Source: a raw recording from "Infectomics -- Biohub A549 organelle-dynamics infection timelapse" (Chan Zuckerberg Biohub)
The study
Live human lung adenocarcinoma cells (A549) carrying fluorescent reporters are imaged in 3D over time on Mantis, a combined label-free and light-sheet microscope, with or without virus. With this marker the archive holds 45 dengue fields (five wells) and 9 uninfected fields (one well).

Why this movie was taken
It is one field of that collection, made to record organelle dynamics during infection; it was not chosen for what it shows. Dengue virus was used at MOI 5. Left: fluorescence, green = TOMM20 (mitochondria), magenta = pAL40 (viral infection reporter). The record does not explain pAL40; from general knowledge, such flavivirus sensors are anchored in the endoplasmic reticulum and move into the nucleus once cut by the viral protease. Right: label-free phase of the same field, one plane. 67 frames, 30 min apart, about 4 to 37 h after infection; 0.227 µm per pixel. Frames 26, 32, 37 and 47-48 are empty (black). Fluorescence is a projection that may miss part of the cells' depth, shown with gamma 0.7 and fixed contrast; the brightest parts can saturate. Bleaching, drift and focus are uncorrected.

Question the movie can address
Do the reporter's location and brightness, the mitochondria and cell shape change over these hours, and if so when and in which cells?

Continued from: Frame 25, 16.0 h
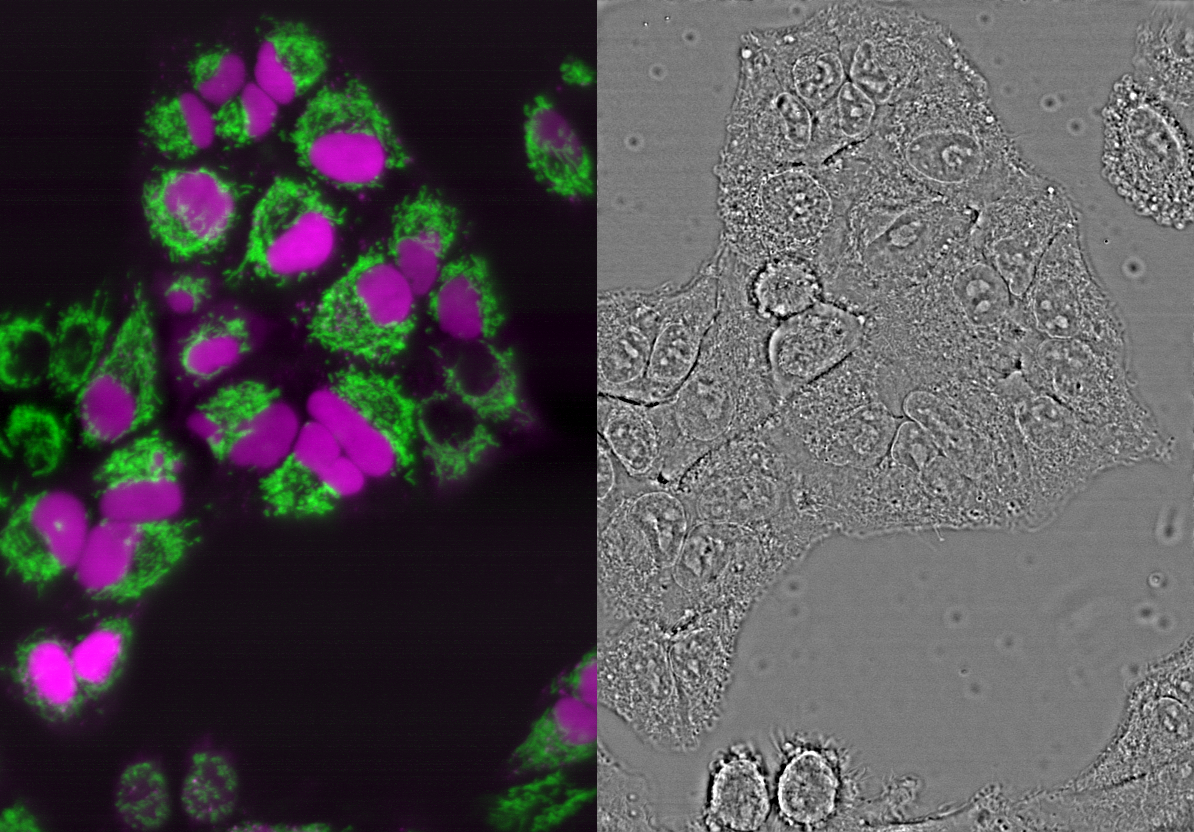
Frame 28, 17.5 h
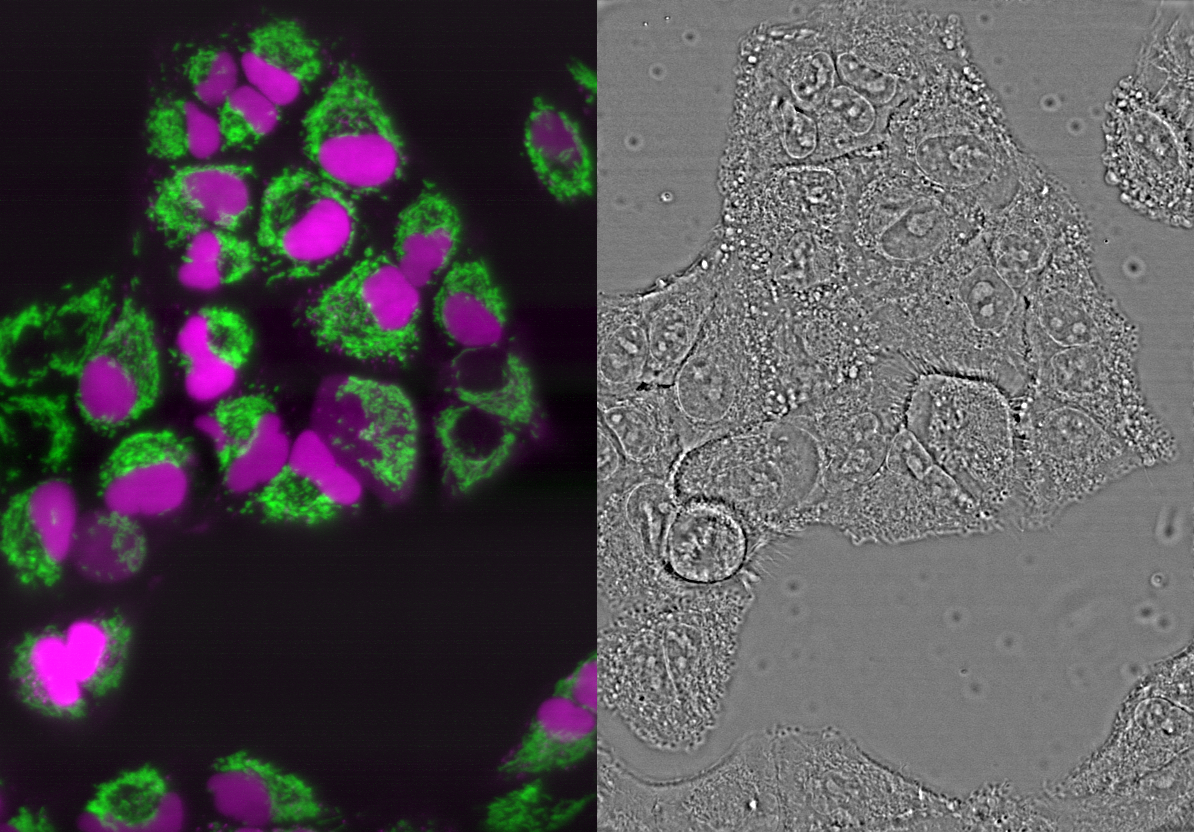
Two more sensor-positive cells enter mitosis and the latest divisions finish, so the cell cycle is still running in cells that probably contain viral protease. At 17.0 h pAL40 still fills the elongated nucleus of the lower central cell and that of a lower left cell. By 17.5 h both have pulled in their margins, leaving fine fringes that are probably retraction fibres, and pAL40 has spread to their edges, as expected after nuclear envelope breakdown. Their TOMM20 mass lies to one side, more granular in the fully rounded lower left cell. The latter's upper neighbour has a sharper, contracted outline but an intact pAL40-filled nucleus, so it may follow.

The notch and bottom-edge daughters have flattened by 17.0 h, with pAL40 back in their nuclei and mitochondria extended again. The lower notch daughter's new nucleus is dumbbell-shaped, wrapped around one side of a compact mitochondrial mass at 17.0 and 17.5 h, so a nucleus can be deformed within about an hour of division and still hold the reporter. The upper notch daughter is now close to its sister's size, so its smallness at 16 h was mostly a projection effect. The left-edge cells remain pAL40-negative.

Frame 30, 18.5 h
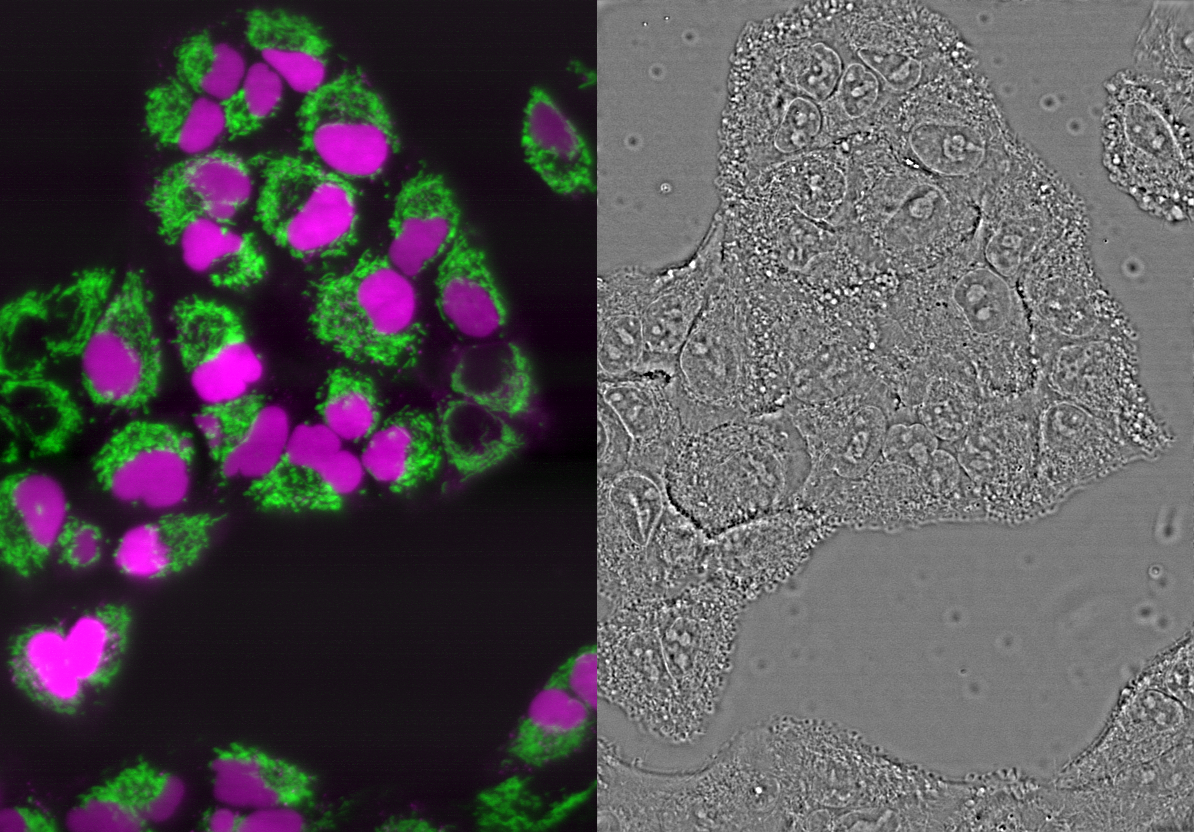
Both cells caught in mitosis at 17.5 h complete division, so sensor-positive cells can still exit mitosis and rebuild their nuclei. At 18.0 h the daughters hold dim, diffuse pAL40 and sparse, granular TOMM20. By 18.5 h pAL40 is concentrated in their nuclei, probably by re-import of already cleaved sensor once the envelope re-forms, and they have flattened with denser mitochondrial networks.

The lower central daughters match in size and brightness. The lower left pair does not: one has a bright nucleus and a trailing mitochondrial network, while its sister, squeezed between neighbours, looks small and dim. Unequal division is possible, but the projection may miss part of a still-rounded cell, as with the upper notch daughter at 16 h.

The contracted neighbour expected to follow has kept its filled nucleus, so its sharp outline did not signal imminent mitosis. Several sensor-positive nuclei are lobed or indented beside their mitochondria, perhaps pressed by crowded perinuclear organelles. The left-edge cells remain pAL40-negative.

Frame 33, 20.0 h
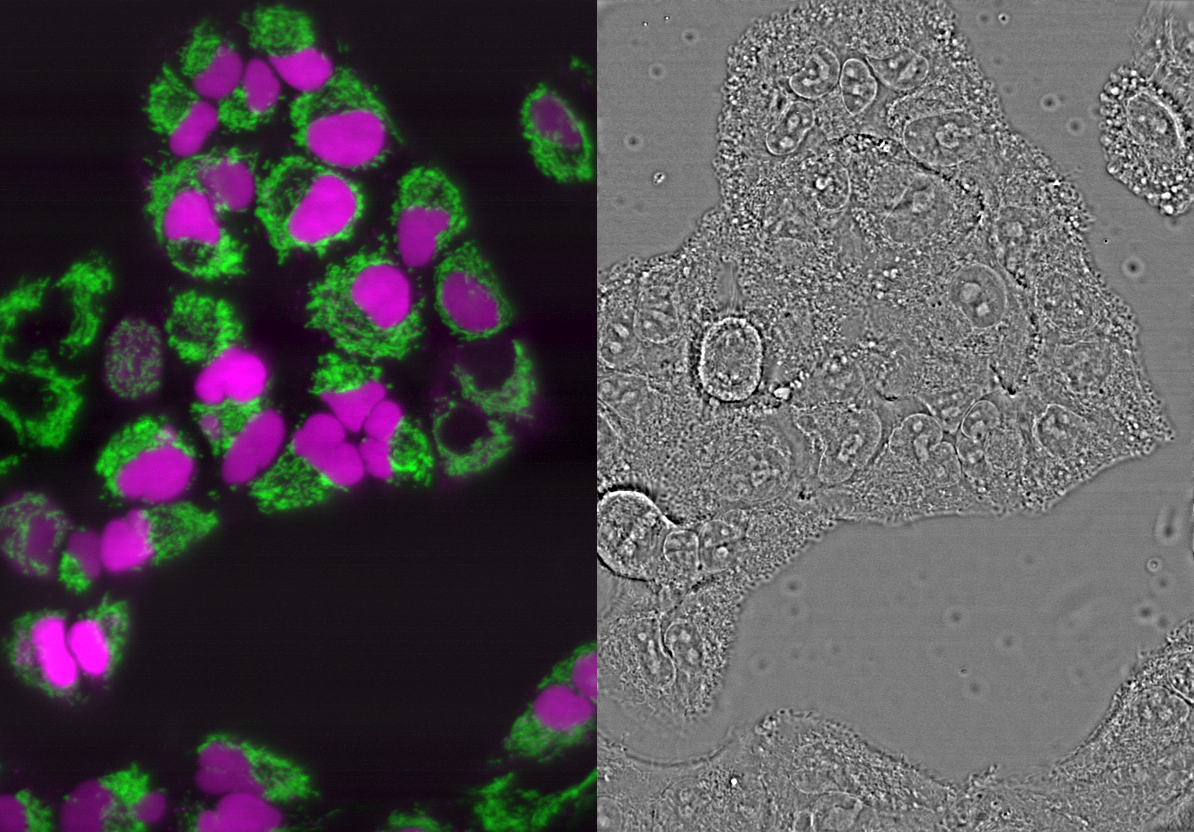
Two more sensor-positive cells round up, so the division wave goes on, again in cells that probably contain viral protease. At 19.0 h the cell beside the left-edge group was still spread, with a pAL40-filled nucleus. By 20.0 h it is a compact oval, its TOMM20 network is short fragments and pAL40 is dim and diffuse throughout, as expected after nuclear envelope breakdown. The large lower left cell beside the recent daughters has also rounded, but its pAL40 remains somewhat stronger centrally, so dispersal may be less complete. Earlier divisions make mitosis likelier than death, though neither cell has yet divided.

The small lower left daughter has flattened and regained a larger pAL40-filled nucleus, supporting incomplete projection at 18.5 h, yet it stays dimmer than its sister, so unequal division remains possible. In the lower central group, lobed nuclei crowd together with mitochondria on their outer sides, perhaps reflecting packing. Interphase TOMM20 networks remain extended, and the left-edge cells are still pAL40-negative.

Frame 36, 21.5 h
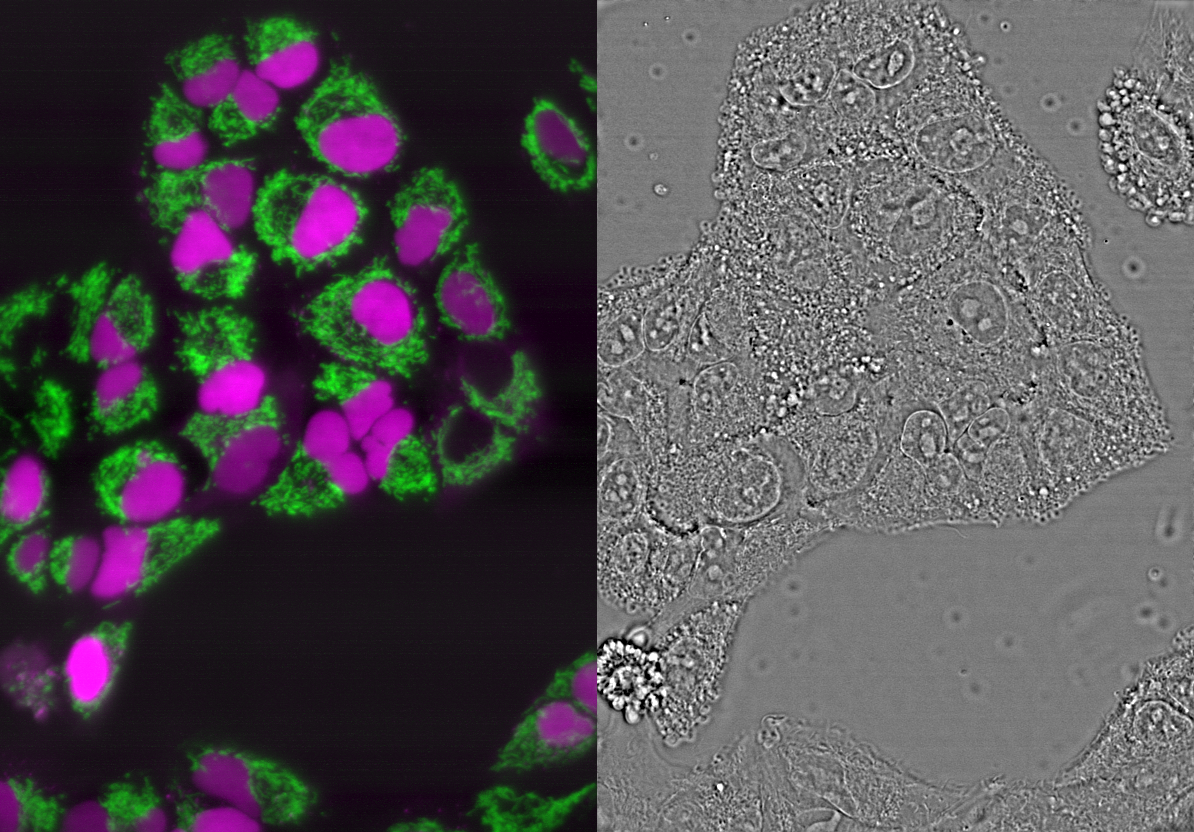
A cell in the most strongly activated lineage now appears to die. At 20.0 h both daughters below the island were spread, with bright nuclei. By 20.5 h the left one is contracting and blebbing, and by 21.0 h it is a cluster of blebs with pAL40 in separate clumps and sparse, punctate TOMM20. By 21.5 h its pAL40 is faint and diffuse. This fits apoptosis, with nuclear fragmentation and then leakage or breakdown of the reporter, though lifting out of the imaged depth could add to the fading. Dengue can trigger apoptosis, but reporter load or light stress could also contribute. Its sister keeps a bright, intact nucleus, so strong activation alone does not set the time of death.

The rounded cell beside the left-edge group has divided by 20.5 h, confirming mitosis; its daughters then spread with pAL40-filled nuclei and extended networks. The lower left cell has probably divided too, with two pAL40-positive cells of unequal brightness in its place. Other cells' mitochondria remain threadlike.

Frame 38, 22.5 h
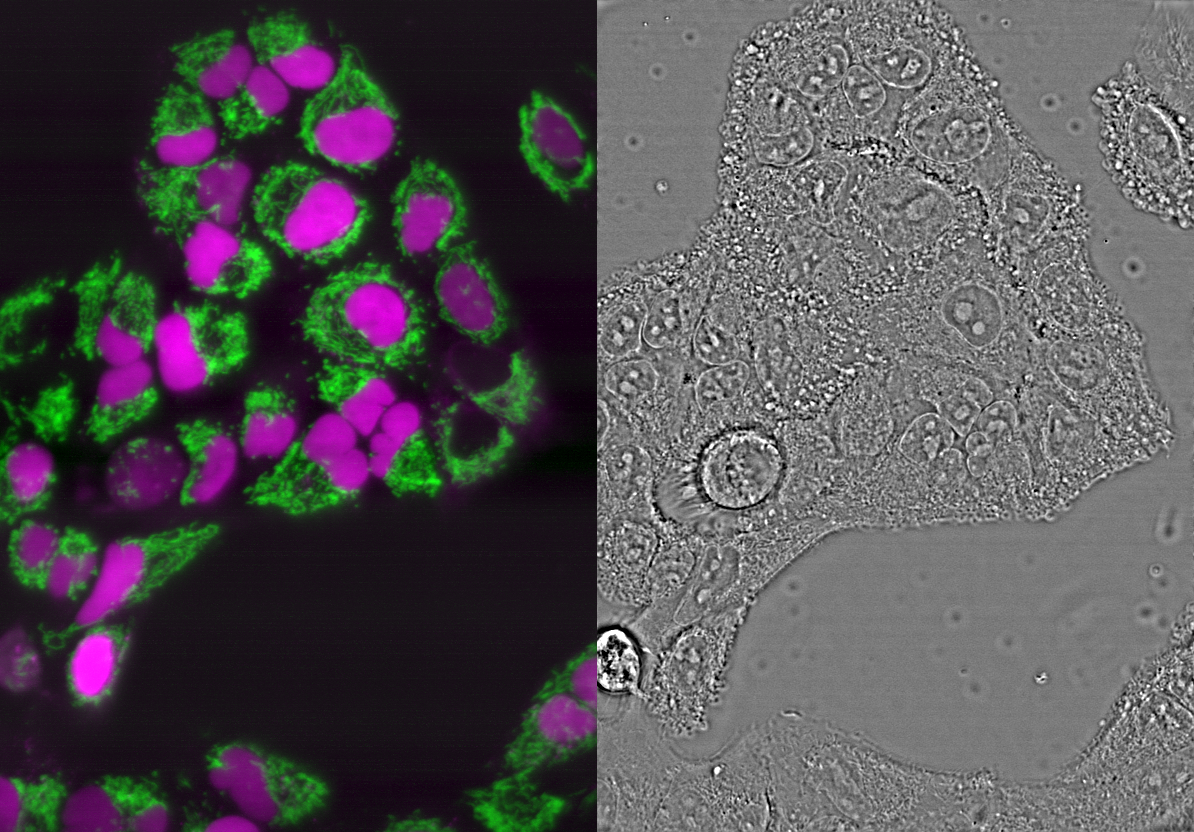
Division still outpaces death, even in cells whose sensor suggests active viral protease. The large cell above the recent lower left daughters, whose outline had already contracted at 17.5 h, finally rounds: it had a pAL40-filled nucleus at 21.5 h, and by 22.5 h it is a sphere trailing probable retraction fibres, with pAL40 dim and diffuse throughout and TOMM20 reduced to scattered fragments, matching mitosis after nuclear envelope breakdown. To its right, two smaller cells with pAL40-positive nuclei replace one larger, dimmer nucleus, so that cell probably divided in about an hour, though its rounding is not seen here. Above them, the bright nucleus of the lower notch daughter has swung from below its mitochondria to their left, perhaps as space opened around the dividing cells.

The dying cell below the island has condensed from a bleb cluster into a compact, refractile remnant with faint pAL40 and almost no TOMM20, supporting apoptosis over simple detachment. Its sister remains bright, with an intact nucleus. Interphase networks stay threadlike, and the left-edge cells stay pAL40-negative.

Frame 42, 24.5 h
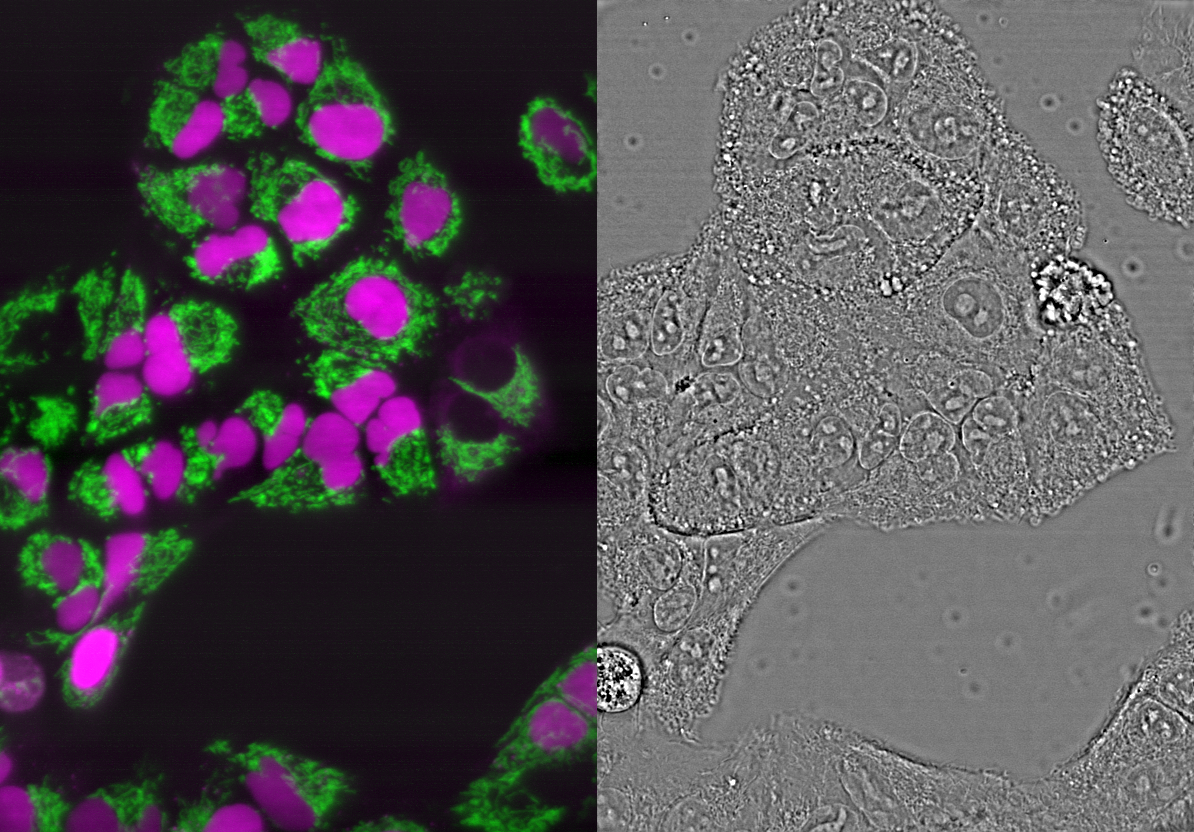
A second cell now appears to die, abruptly. The right-edge cell was still spread at 24.0 h, with a moderately pAL40-positive nucleus and threadlike TOMM20. By 24.5 h it has collapsed into a rough cluster of blebs with scattered TOMM20 fragments and no distinct nuclear pAL40. Apoptosis fits, with reporter leaking out or degrading, although lifting beyond the imaged depth could add to the loss. This nucleus was dimmer than many that survive, so reporter brightness again fails to predict death. The earlier dying cell has become a granular sphere.

The rounded cell above the lower left daughters has divided by 23.0 h, confirming mitosis. Its two daughters regain nuclear pAL40, and their mitochondria spread as they flatten by 24.5 h.

Several activated nuclei grow more lobed. Both notch daughters are affected: the upper one's nucleus becomes elongated and indented, and the lower one's brighter nucleus pinches into two lobes, each beside dense mitochondria. Crowded perinuclear organelles, possibly including virus-remodelled ER, might press on them, but crowding or envelope defects after mitosis could contribute. Surviving interphase networks remain threadlike.

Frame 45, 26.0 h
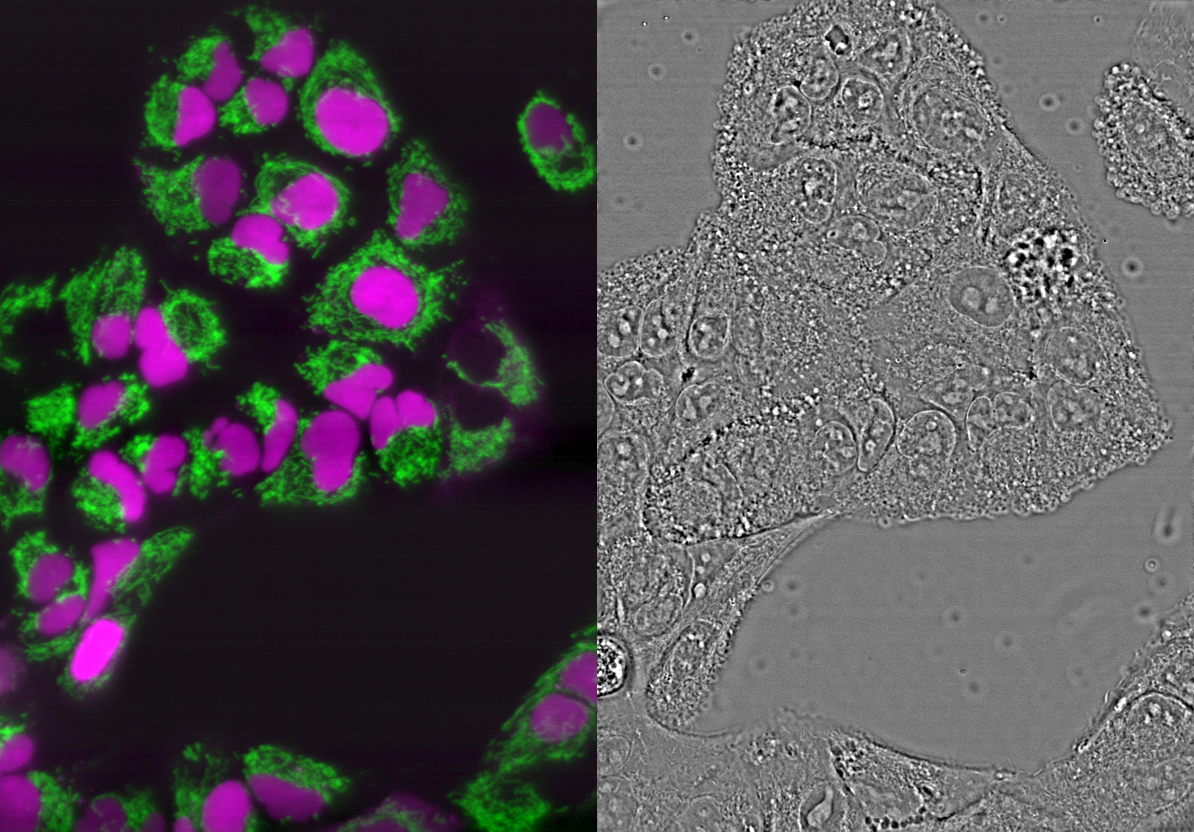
Activated nuclei are being reshaped within half-hour steps while their cells stay spread. The upper notch daughter's nucleus is a bent rod at 25.0 h, rounder by 25.5 h and lobed against its mitochondria by 26.0 h. Such rapid, reversible change fits shifting cytoskeletal and organelle pressure. A small lower-island nucleus behaves differently: it divides into several lobes at 25.5 h and still carries small buds at 26.0 h, so a weak lamina or a defect left by its recent division is possible there. In both, pAL40 stays confined, so these envelopes remain functional.

Beside the lower notch daughter's two-lobed nucleus, mitochondria become arranged as a ring around a TOMM20-poor centre. A centrosome-Golgi region or virus-remodelled ER could occupy it, but neither is labelled.

The second dying cell loses its last TOMM20 fragments and becomes a loose granular cluster, consistent with late apoptosis. Its two lower right-edge neighbours still have dark nuclei and only faint cytoplasmic pAL40: they are unactivated, or express too little to tell. I see no clear division within the island, and interphase mitochondria remain threadlike.

